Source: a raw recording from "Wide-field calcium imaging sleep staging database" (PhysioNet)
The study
A collection of widefield GCaMP recordings from 12 mice at 16.81 Hz, each divided into 10 s epochs that the authors scored as wake, NREM sleep, REM sleep or artefact. As its name says, the database concerns sleep staging with calcium imaging.

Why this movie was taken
It is one minute of one recording of mouse Ms1, picked by those preparing the file to hold a change of state if there was one, not for what the images show; it may be uneventful. The authors scored 0-30 s as awake and 30-60 s as NREM sleep. It is a single view of the whole dorsal cortex, front apparently up; single cells are not resolved. Grey level is the processed GCaMP (calcium) signal: mid-grey is baseline, white +1.3%, black -1.3%; outside the brain is black. There are 504 frames over 60 s, each the mean of 2 (about 0.12 s per frame). Frames are enlarged 4-fold; scale not recorded. Contrast is fixed within this movie but differs between movies. The whole-brain mean appears to have been removed, so activity shared by the whole cortex is hidden and regions can look opposed. No stimulus is mentioned; the GCaMP version and mouse line are not given.

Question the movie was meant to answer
Does the pattern of cortical calcium activity, in space or time, differ between epochs scored as awake and as NREM sleep, and if so how?

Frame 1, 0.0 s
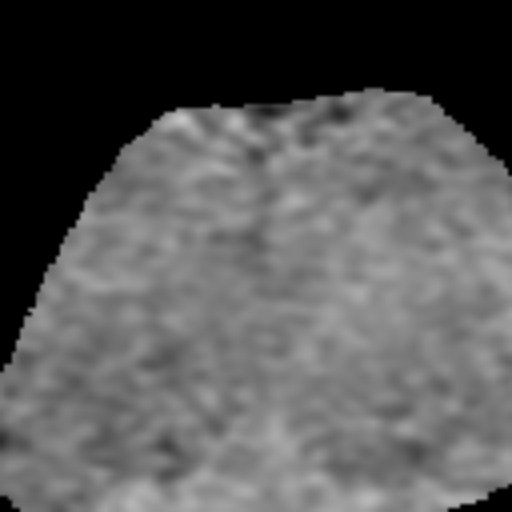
The dorsal cortex of both hemispheres is in view, with frontal and motor areas toward the nose, somatosensory cortex behind and to the sides, and retrosplenial cortex flanking the posterior midline with visual cortex lateral to it. GCaMP brightens when calcium enters active cells, so each point pools the spiking and synaptic input of many neurons and their processes, slowed by the sensor. In other work, waking arousal systems (acetylcholine, noradrenaline) keep cortical neurons depolarised and firing out of step, whereas in NREM sleep their withdrawal lets corticothalamic networks alternate between active and silent periods, seen as large slow waves. The recording asks whether calcium patterns change in this way as the mouse passes from scored wake to scored NREM.

At this moment the cortex shows no large regional event: most areas sit near baseline with a fine, weak mottle, which fits desynchronised waking but is probably partly noise. Posterior cortex is slightly below the brain mean in patches on both sides, and the rearmost margin slightly above it. The sharper contrast at the frontal midline may come from vessels or motion. Removing the whole-brain mean would hide any shared activity, and one frame cannot establish the state.

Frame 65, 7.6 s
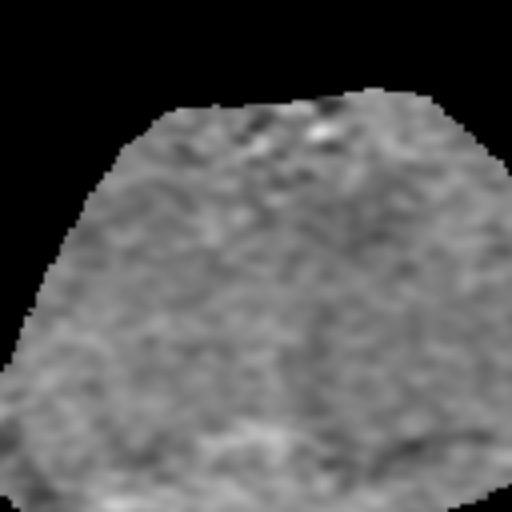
The cortex stays in the low-amplitude, patchy regime expected of a waking mouse, but medial frontal/motor cortex shows soft swings lasting about a second. One hemisphere rises to about 0.3% above the brain mean at 1.0 s and is back near it by 1.7 s, while its partner hardly changes; a weaker rise follows at 5.1 s. Lateral frontal cortex of the other hemisphere then falls to about 0.4% below the mean at 6.2-6.6 s and recovers by 7.6 s. These swings are smooth and outlast GCaMP's rise, so local populations are probably being driven and released out of step. Mean removal or blood volume could contribute, and none of them spreads as a wave.

The posterior midline, around retrosplenial cortex, is more persistent, staying slightly above the mean throughout while tissue lateral to it on one side is often lower. This could be a modest regional difference in activity, but the lower signal narrows to a curved band by 7.6 s, which suggests a vessel and blood-volume changes. The frontal midline keeps flickering in fine bright-dark pairs, strengthening the vessel or motion reading.

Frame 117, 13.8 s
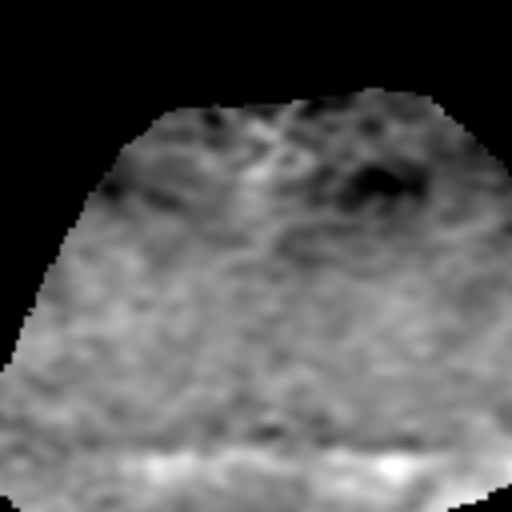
The cortex keeps its low-amplitude waking pattern until about 13.6 s. Medial frontal/motor cortex of both hemispheres rises softly together at 8.1-8.6 s, by nearly 0.2%, and has faded by 9.5 s; shared drive to the two sides is the simplest neural reading, though midline blood volume could contribute. A weaker front-low, back-high pattern at 10.7 s loses its frontal part within a second, but the posterior midline stays strongly raised from about 11.5 to 13.5 s, with a low band beside it. A small change of brain position or venous volume would explain that lasting pair better than steady retrosplenial firing.

At 13.7 s the frontal cortex of both hemispheres drops well below the brain mean within about 0.1 s, most deeply in a compact motor/frontal patch on one side, while the rear margin rises across the midline and the posterior-midline patch vanishes. A local silent period resembling a slow wave is possible even in scored wake. Movement is at least as likely: the change is abrupt and uneven between hemispheres, with streaks and sharp borders, and brain shift could produce these. Mean removal may also lift the middle cortex slightly.

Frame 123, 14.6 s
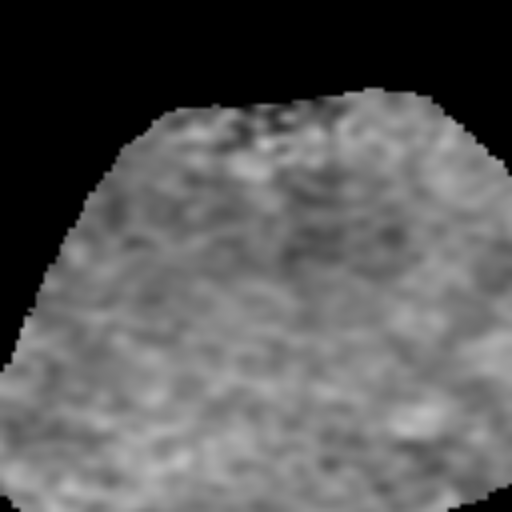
The frontal cortex recovers from its dip: the deep motor/frontal low holds until about 14.3 s, weakens by 14.4 s and is nearly gone at 14.6 s, so it lasted about 0.8 s. Meanwhile a weaker low builds behind it in medial motor cortex of both hemispheres, reaching 0.4-0.5% below the mean at 14.2-14.3 s, about half a second after the frontal fall, and lingers faintly after the deep patch clears. This delayed, bilateral low is well above the background fluctuation, so a real fall in motor firing extending backward is possible; it does not pass on into the cortex behind as a full travelling wave would.

The rear margin stays high for the same period and then collapses with the frontal low. Such locked, opposite changes at the two ends, with a straight-edged rear band, favour a brief movement of the brain or head that then settled. The recovery is too quick for a typical blood-volume response, so that part of my earlier explanation now looks less likely. Cortex otherwise returns to its weak, patchy waking pattern, with no sign of sustained slow waves.

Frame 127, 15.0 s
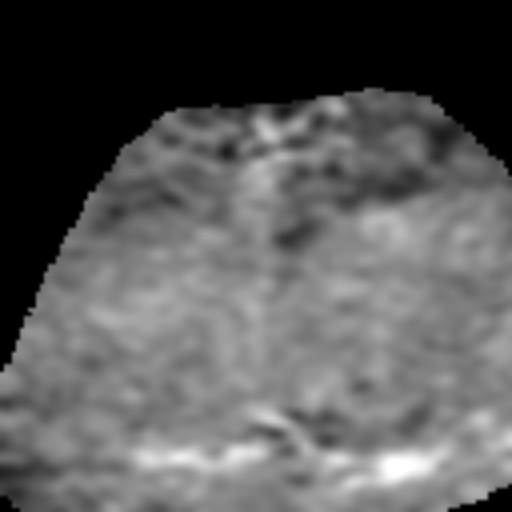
The mouse has probably moved again: the front-low, back-high pattern returns only about 0.1 s after the cortex had settled. The rear margin rises first, at 14.7 s. By 14.8 s it is strongly high, with a thin low strip just in front, and a curved bright-dark line appears at the posterior midline. Paired opposite edges like these are what a displaced vessel would give, perhaps a venous sinus behind retrosplenial cortex, and they strengthen the movement reading.

The frontal low starts at 14.8 s in one hemisphere, peaks at 14.9 s with a sharp rear border, and has eased slightly by 15.0 s. A separate low spot beside the midline, in medial motor cortex, hardly travels. A local silent period is not excluded, but nothing sweeps across the cortex as a slow wave might.

Middle cortex sits slightly high. In other work, movement in waking mice raises cortical calcium broadly, but mean removal would hide that and could itself produce this small offset.

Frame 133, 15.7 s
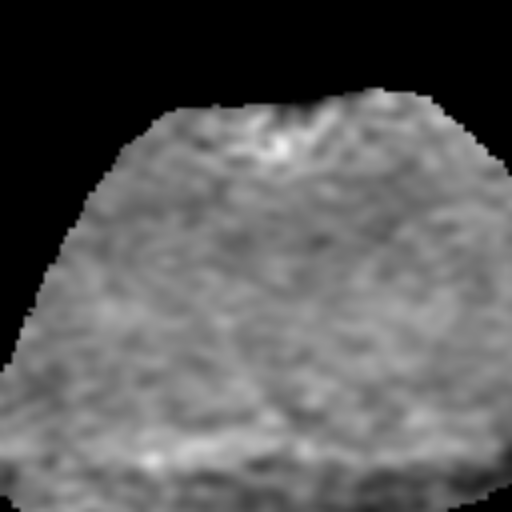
The frontal cortex recovers again. At 15.1 s the deep low still has its sharp rear border, and by 15.3 s it has become shallower and more even across motor cortex of both hemispheres. By 15.4 s only a faint, diffuse low remains, and it nearly disappears by 15.7 s. This second dip lasted about half a second, similar to the first and in much the same place.

The curved line at the posterior midline fades by about 15.4 s, as expected if a displaced vessel returns to position. The rear band, however, brightens again on one side at 15.4 s, after the frontal low has largely cleared, so the two ends are less tightly locked than I said earlier. The tissue behind the band then turns low, perhaps because the brain settles slightly off its starting position.

Movement remains the likelier cause. The softer, bilateral fading low could include a real fall in motor-cortex firing, but it shows no clear travelling front. Middle cortex returns to weak, patchy waking activity.

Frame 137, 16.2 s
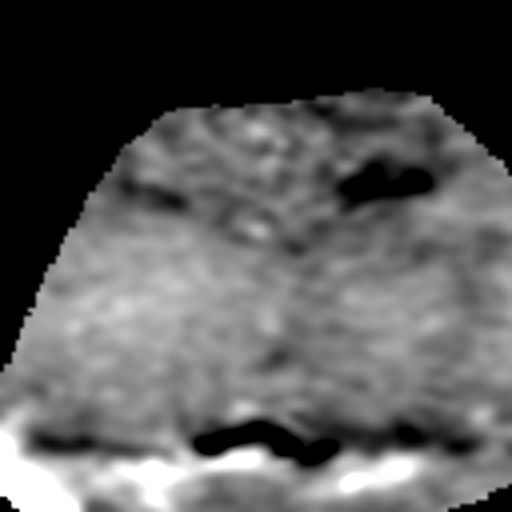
The mouse has probably moved a third time, and more strongly: displacement appears first behind retrosplenial cortex and then in frontal cortex, the order seen in the second event. The rear margin is strongly high by 15.9 s. A low line forms in front of it at 16.0 s and by 16.2 s runs nearly the full width, bending at the midline, as expected if a transverse venous sinus and its midline junction had shifted.

A compact motor/frontal low appears in one hemisphere at 16.0 s and deepens to 16.2 s, with a thinner, roughly mirrored low opposite. Local silencing of motor neurons remains possible, but nothing travels through the cortex between the two ends.

Lateral middle cortex, probably somatosensory, rises gradually from 16.0 s, more in one hemisphere. Subtracting a single whole-brain mean cannot create that asymmetry, so movement-related sensory activity may contribute, though tilt could too.

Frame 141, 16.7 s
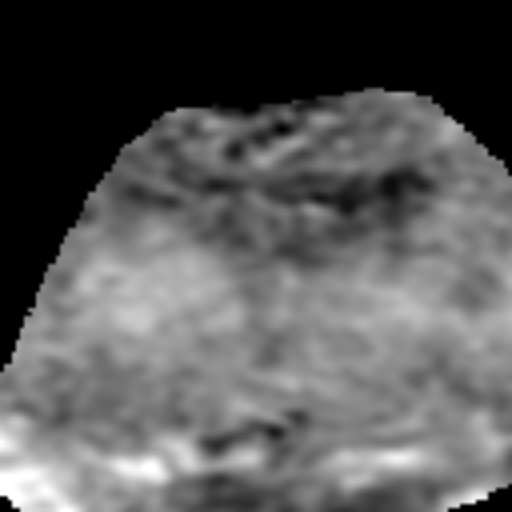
The mouse's third movement peaks and then settles, while a slower rise in lateral middle cortex outlasts its sharpest effects. The presumed sinus line is fullest at 16.3 s, breaks up by 16.5 s except near the midline, and is only a faint remnant by 16.6 s. The compact frontal low peaks slightly later, at about 16.5 s, then shrinks, so the rear again leads the front.

Probable somatosensory cortex is raised in both hemispheres at 16.3-16.5 s, with a lower midline between, and stays modestly high at 16.7 s, still more on one side. This smooth, bilateral, lingering rise fits movement-related sensory input with slow GCaMP decay, and makes tilt alone less likely than I suggested, though a residual shift remains possible.

By 16.7 s a shallow low spans medial motor cortex of both hemispheres. Its firing may have fallen, or merely risen less than the brain mean; no travelling front supports a slow wave.

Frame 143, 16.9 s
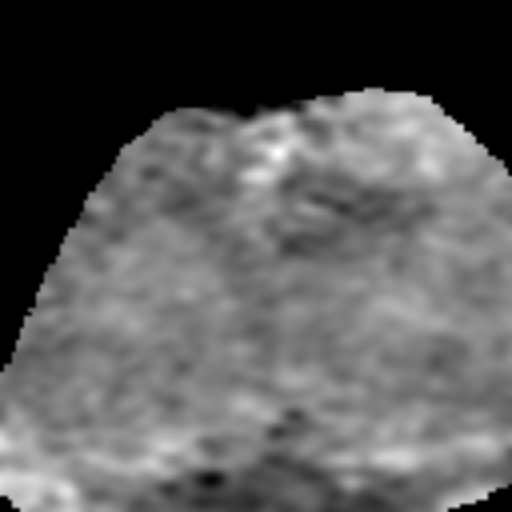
The cortex settles from the third movement, with the two ends and the middle returning toward baseline together. The motor/frontal low fades steadily through 16.8 s, leaving by 16.9 s a shallow remnant in medial motor cortex, mostly in the hemisphere that dipped deepest. It fades in place, without travelling backward as a slow wave might.

Probable somatosensory cortex loses most of its bilateral rise in the same 0.2 s. GCaMP decay after brief sensory input could still explain this, but my argument from a lingering signal is weaker now: the rise ends almost with the frontal low, so mean removal or brain position may have contributed more.

At 16.9 s the frontal pole of that same hemisphere rises above the mean, most sharply at the midline. Rebound firing is possible, but the midline's earlier bright-dark flicker makes vessel or tissue displacement likelier there. The rear margin weakens but keeps a low behind it, so the brain has probably not fully returned to position.

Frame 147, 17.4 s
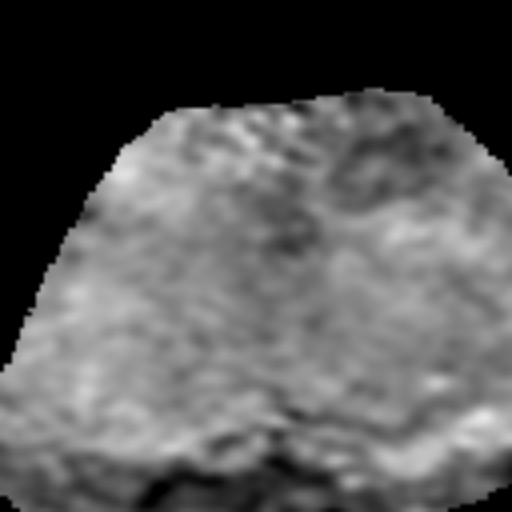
The mouse has probably not stopped moving, so my reading that it had settled was premature. The frontal pole that rose at 16.9 s drops below the brain mean at 17.1 s, is high again at 17.2-17.3 s, and by 17.4 s holds a compact low with a sharp rear border. A whole patch reversing this quickly is hard to explain by firing filtered through slow GCaMP decay, so rebound firing there now looks unlikely.

Behind retrosplenial cortex, the rear edge turns low while a band just in front stays high, and by 17.3 s thin bright-dark lines return at the midline, more on one side. Again the rear changes before the frontal low, as in a shifting sinus. The low beside the midline in medial motor cortex recurs in place without spreading.

Lateral cortex opposite the frontal low rises gently at 17.3-17.4 s. Movement-related sensory input may contribute, but tilt could too. No slow wave crosses the cortex.

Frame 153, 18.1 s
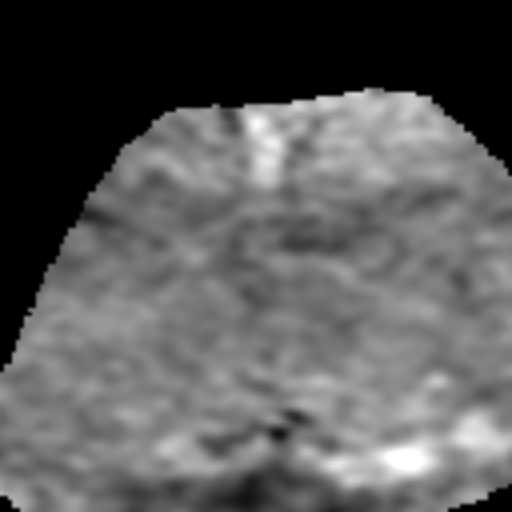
The mouse is probably still moving, and its cortex shows no slow wave. The frontal low in one hemisphere narrows at 17.5 s to a line with a raised patch just behind it. Both strengthen at 17.7 s, ease at 17.8 s and nearly vanish by 17.9 s. This side-by-side pair suits a shifted vessel or tissue edge better than a silenced population of motor neurons. The presumed sinus lines at the posterior midline also peak at 17.7 s, so here the rear does not lead the front as before.

The frontal low returns farther laterally at 18.0 s, then the frontal pole turns high at 18.1 s, again too abrupt a reversal for GCaMP decay alone.

Two features last longer. The medial motor low stays in place before broadening at 18.1 s, so a local fall in firing is possible. Posterior lateral tissue, perhaps near visual cortex, stays high in one hemisphere; its position at the margin favours a lasting tilt. Elsewhere, the middle cortex keeps only weak, patchy activity.

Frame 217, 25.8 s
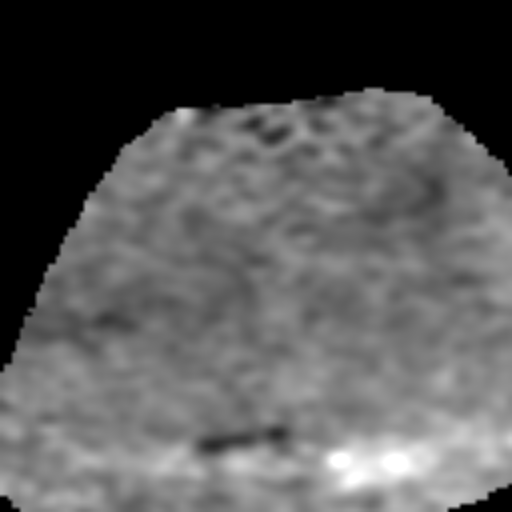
The mouse's cortex moves from abrupt jolts to slower regional shifts. Probable somatosensory cortex drifts down in both hemispheres once the movements stop, from slightly above the brain mean at 17-18 s to about 0.3% below it on one side and 0.15% on the other by 24 s. Declining sensory drive in a quieter mouse would fit this slow fall; residual displacement, blood volume or mean removal could contribute to its asymmetry. The frontal/motor wedge of one hemisphere peaks at 21.9-22.4 s and fades by 24.8 s, and medial motor cortex on that side rises softly with it. Local firing is possible, but the wedge's sharp rear edge also suits displacement or blood volume.

Posterior lateral cortex on that side steps up at 18-20 s and remains high in every frame, supporting a lasting offset from movement over continuous visual-cortex firing. At 23.9-24.8 s posterior cortex of both hemispheres rises equally, by about 0.2%, with a low band ahead of it, and sinks back by 25.8 s. This smooth, symmetrical second of activity is a fair candidate for shared retrosplenial and visual firing. As it ends, the frontal cortex begins to fall and a sharp low line returns at the posterior midline, suggesting the presumed sinus has shifted again. No repeating slow waves cross the cortex.

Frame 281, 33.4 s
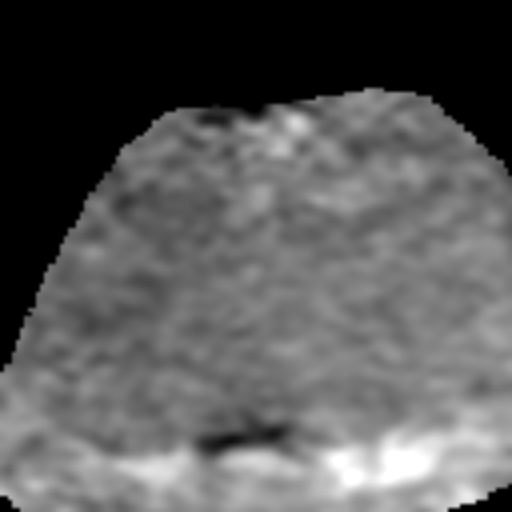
The cortex passes the scored wake-to-NREM boundary at 30 s with no lasting switch in activity. Before it, at 25.9-26.2 s, frontal cortex dips about 0.3% in both hemispheres, more in one, as the presumed sinus line darkens, and recovers by 26.7 s: a smaller copy of the earlier movement-like disturbances. The frontal/motor wedge then rises at 27.0-27.8 s, with medial motor cortex beside it. At 30.8-31.3 s, just after the boundary, the frontal pole swings low, high and low again within half a second. Such reversals are hard to explain by firing seen through slow GCaMP decay, so small movements probably continue.

Probable somatosensory cortex opposite the wedge stays about 0.3% below the mean throughout and is briefly deepest, about 0.5%, at 31.1 s. Its low predates the boundary and is nearly level across it, so it does not mark sleep onset; reduced sensory drive, blood volume or a lasting offset remain possible.

The presumed sinus line nearly fades by 31 s, then is strong again at 32.9-33.4 s as the bright band behind it extends to both sides. Position or venous blood volume is probably still changing, so this contrast is not evidence of NREM firing. Mean removal would hide slow waves shared by the whole cortex.

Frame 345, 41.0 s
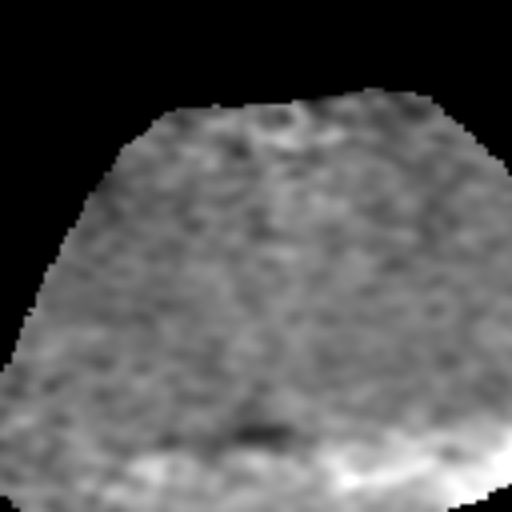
In the first ten seconds of scored NREM, frontal cortex swings both softly and abruptly, without a regular slow-wave rhythm. The frontal/motor wedge is raised from about 34 to 36 s, with its usual rear edge, and drops quickly at 36.1-36.7 s. At 38.3-38.6 s the frontal pole of that hemisphere falls by up to 0.6%, with a smaller low opposite, just as the presumed sinus line darkens; a similar frontal low appears at 40.6 s. Both match the earlier movement-like pattern, so shifts in position are likelier than silent periods.

The rise between them is different: medial motor cortex brightens softly and farther back from about 39.2 s, peaks at 39.6-39.8 s and is gone by 40.5 s. It reaches 0.4% above the mean in one hemisphere while the other only climbs back to about the mean. Synchronous firing of a medial motor network would fit its duration of about a second, but it resembles the rises seen in scored wake near 8.5 and 28 s in both shape and size, so it is not special to NREM and is not followed by a train of waves.

Probable somatosensory cortex remains low, mostly on one side, and begins to recover after 37 s. The persistent posterior band still looks non-neural.

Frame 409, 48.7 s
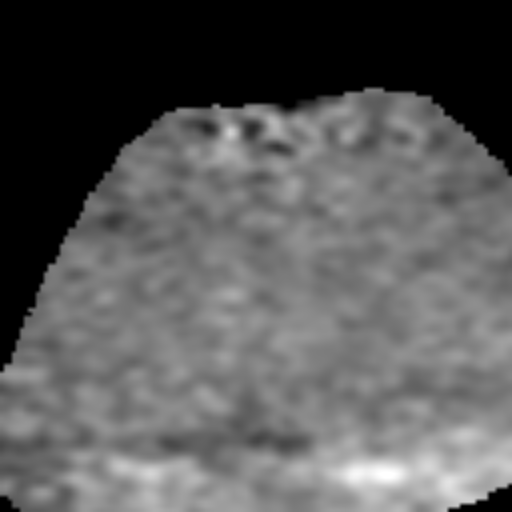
About 10-20 s into scored NREM the cortex changes slowly rather than in waves. Lateral, probably somatosensory, cortex still lies below the brain mean, but on the lower side its deficit shrinks from about 0.2% to 0.13%, continuing the recovery of a low that began in scored wake. Central cortex near the midline has risen from about 0.1% below the mean in the mid-30s to slightly above it. Together these give the soft medial-high, lateral-low contrast seen at 42-47 s. Gradual return of sensory activity or of blood volume could produce it, and so could slow settling of the brain after the earlier movements; it is not a switch that came with NREM scoring.

Medial frontal/motor cortex adds a weak rise near 47.4 s, mainly in one hemisphere and under 0.2%, smaller than several rises in scored wake. In other work, NREM slow waves often involve medial frontal cortex, but this one neither repeats rhythmically nor travels.

The one-sided frontal wedge is no longer dominant, although a faint rear edge remains at 47.4 s. The presumed sinus line fades and returns while the uneven posterior band slowly weakens, so small shifts or venous changes probably continue. The cortex shows no large slow-wave event here; mean removal would hide a shared one.

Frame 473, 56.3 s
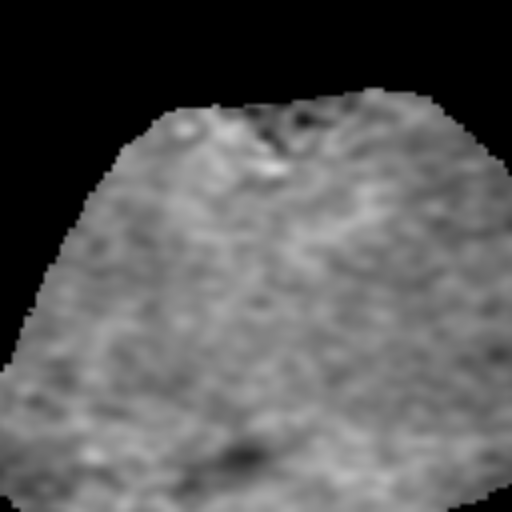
Late in scored NREM, the mouse probably moves briefly twice. The frontal/motor wedge of one hemisphere rises at about 51.5-52.5 s, then drops abruptly from 52.6 s as the presumed sinus line darkens, and probable somatosensory cortex opposite rises by 0.2-0.3% before the pattern fades over about a second. A stronger disturbance follows at 54.4 s. Somatosensory cortex opposite the wedge rises by about 0.5%, peaking at 54.6 s, while the other hemisphere rises only about 0.15%; frontal cortex on the wedge side falls by nearly 0.6%, and the sinus line and rear band strengthen. Most of this is gone by 55.2 s.

The maps match the disturbances of scored wake, so displacement is likely. Sensory input from the movement could drive the smooth somatosensory rise. The frontal low need not be wholly displacement: in mouse motor cortex, micro-arousals under 5 s are accompanied by reduced firing (PMC13183868). Nothing here records muscle tone, so brief arousal remains a guess.

By 56.3 s medial frontal/motor cortex sits softly above the mean, by 0.1-0.2% in both hemispheres. Firing after a silent period is possible, but similar rises occurred in scored wake. The long-lasting posterior band fades while the midline low remains, which suits another change in position or venous blood volume.

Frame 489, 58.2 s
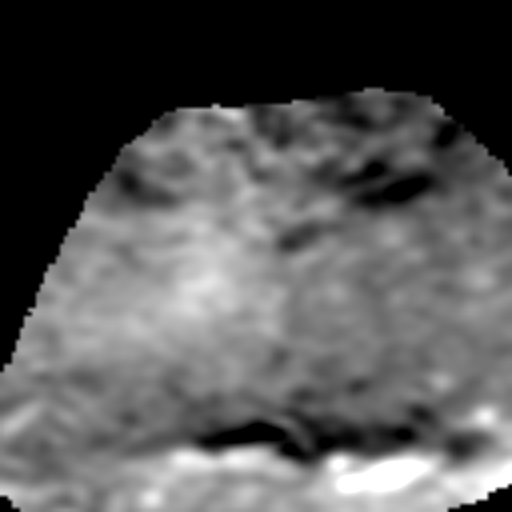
The mouse, still scored as NREM, has probably made an abrupt movement, after almost two seconds in which its cortex changed only weakly. The medial frontal/motor rise persists softly to about 57.3 s and gives way to faint lows in motor cortex of both hemispheres at 57.9 s; synchronous firing followed by a quieter phase could do this, but the swing is small and does not travel.

Medial somatosensory/motor cortex of one hemisphere rises first, by about 0.3% at 58.1 s, when the frontal cortex is still near baseline and the presumed sinus line only faint. One frame later, about 0.1 s, the full movement signature of scored wake is back: frontal lows on both sides, deepest in the hemisphere opposite the rise, the medial motor spot, and the sinus line with a very high rear margin. This smooth rise leading the sharp displacement is a better candidate for real firing than I allowed in earlier events, as sensorimotor cortex becomes active at or just before movement; in other work, some motor-cortex sites raise their firing just before a micro-arousal (PMC13183868). Its sharp edge near the midline still leaves tilt possible. A brief arousal or a twitch would both fit; one 10 s score could include either.

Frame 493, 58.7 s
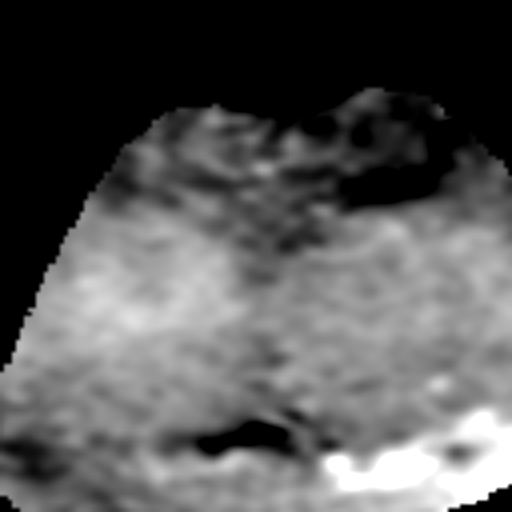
The mouse's movement, still inside scored NREM, builds and is held rather than ending as a single twitch would, so a brief arousal now seems likelier. The frontal low deepens sharply by 58.3 s, reaches the edge of the frontal pole, and stays deep behind its usual sharp border. By 58.7 s it also spans the midline in medial motor cortex. At the rear, the high margin keeps growing on one side while the opposite corner turns low, and the presumed sinus line shortens to its midline part, as expected if the brain is tilting or rotating.

Probable somatosensory cortex behaves differently. The rise opposite the deeper frontal low peaks near the midline at 58.3 s, then softens as its centre moves laterally, while the other hemisphere brightens gently from about 58.4 s. Sensory input recruiting successive body areas as the mouse moves could do this, and the bilateral rise resembles that at 16.3-16.5 s. Changing tilt and mean removal could also contribute, so this is not clear evidence of an NREM slow wave.

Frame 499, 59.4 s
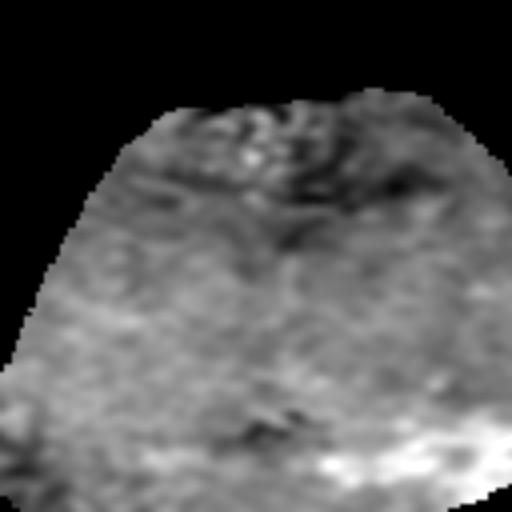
The mouse's movement is held at the front of the brain until about 58.9 s and then relaxes, and its brain probably drifts back toward its resting position over the next 0.5 s. The medial motor low has been deepening since 58.3 s and is deepest, nearly 0.9% below the mean, at 58.8 s. The deep frontal low then shrinks in place to a thin strip, and the presumed sinus line breaks into a midline remnant. The rear margin peaks last, at about 59.0 s, and is still high at 59.4 s, so the return is incomplete. The disturbance has lasted over a second, longer than the first two in scored wake, which supports a brief arousal over a twitch.

Probable somatosensory cortex loses its rise over the same period, leaving a faint lateral and posterior remnant opposite the deeper frontal low. Fading sensory input with GCaMP decay fits this, but so does the brain's return, so my suggestion of successive body areas remains weak. The frontal recovery does not travel, and no slow wave follows within scored NREM.

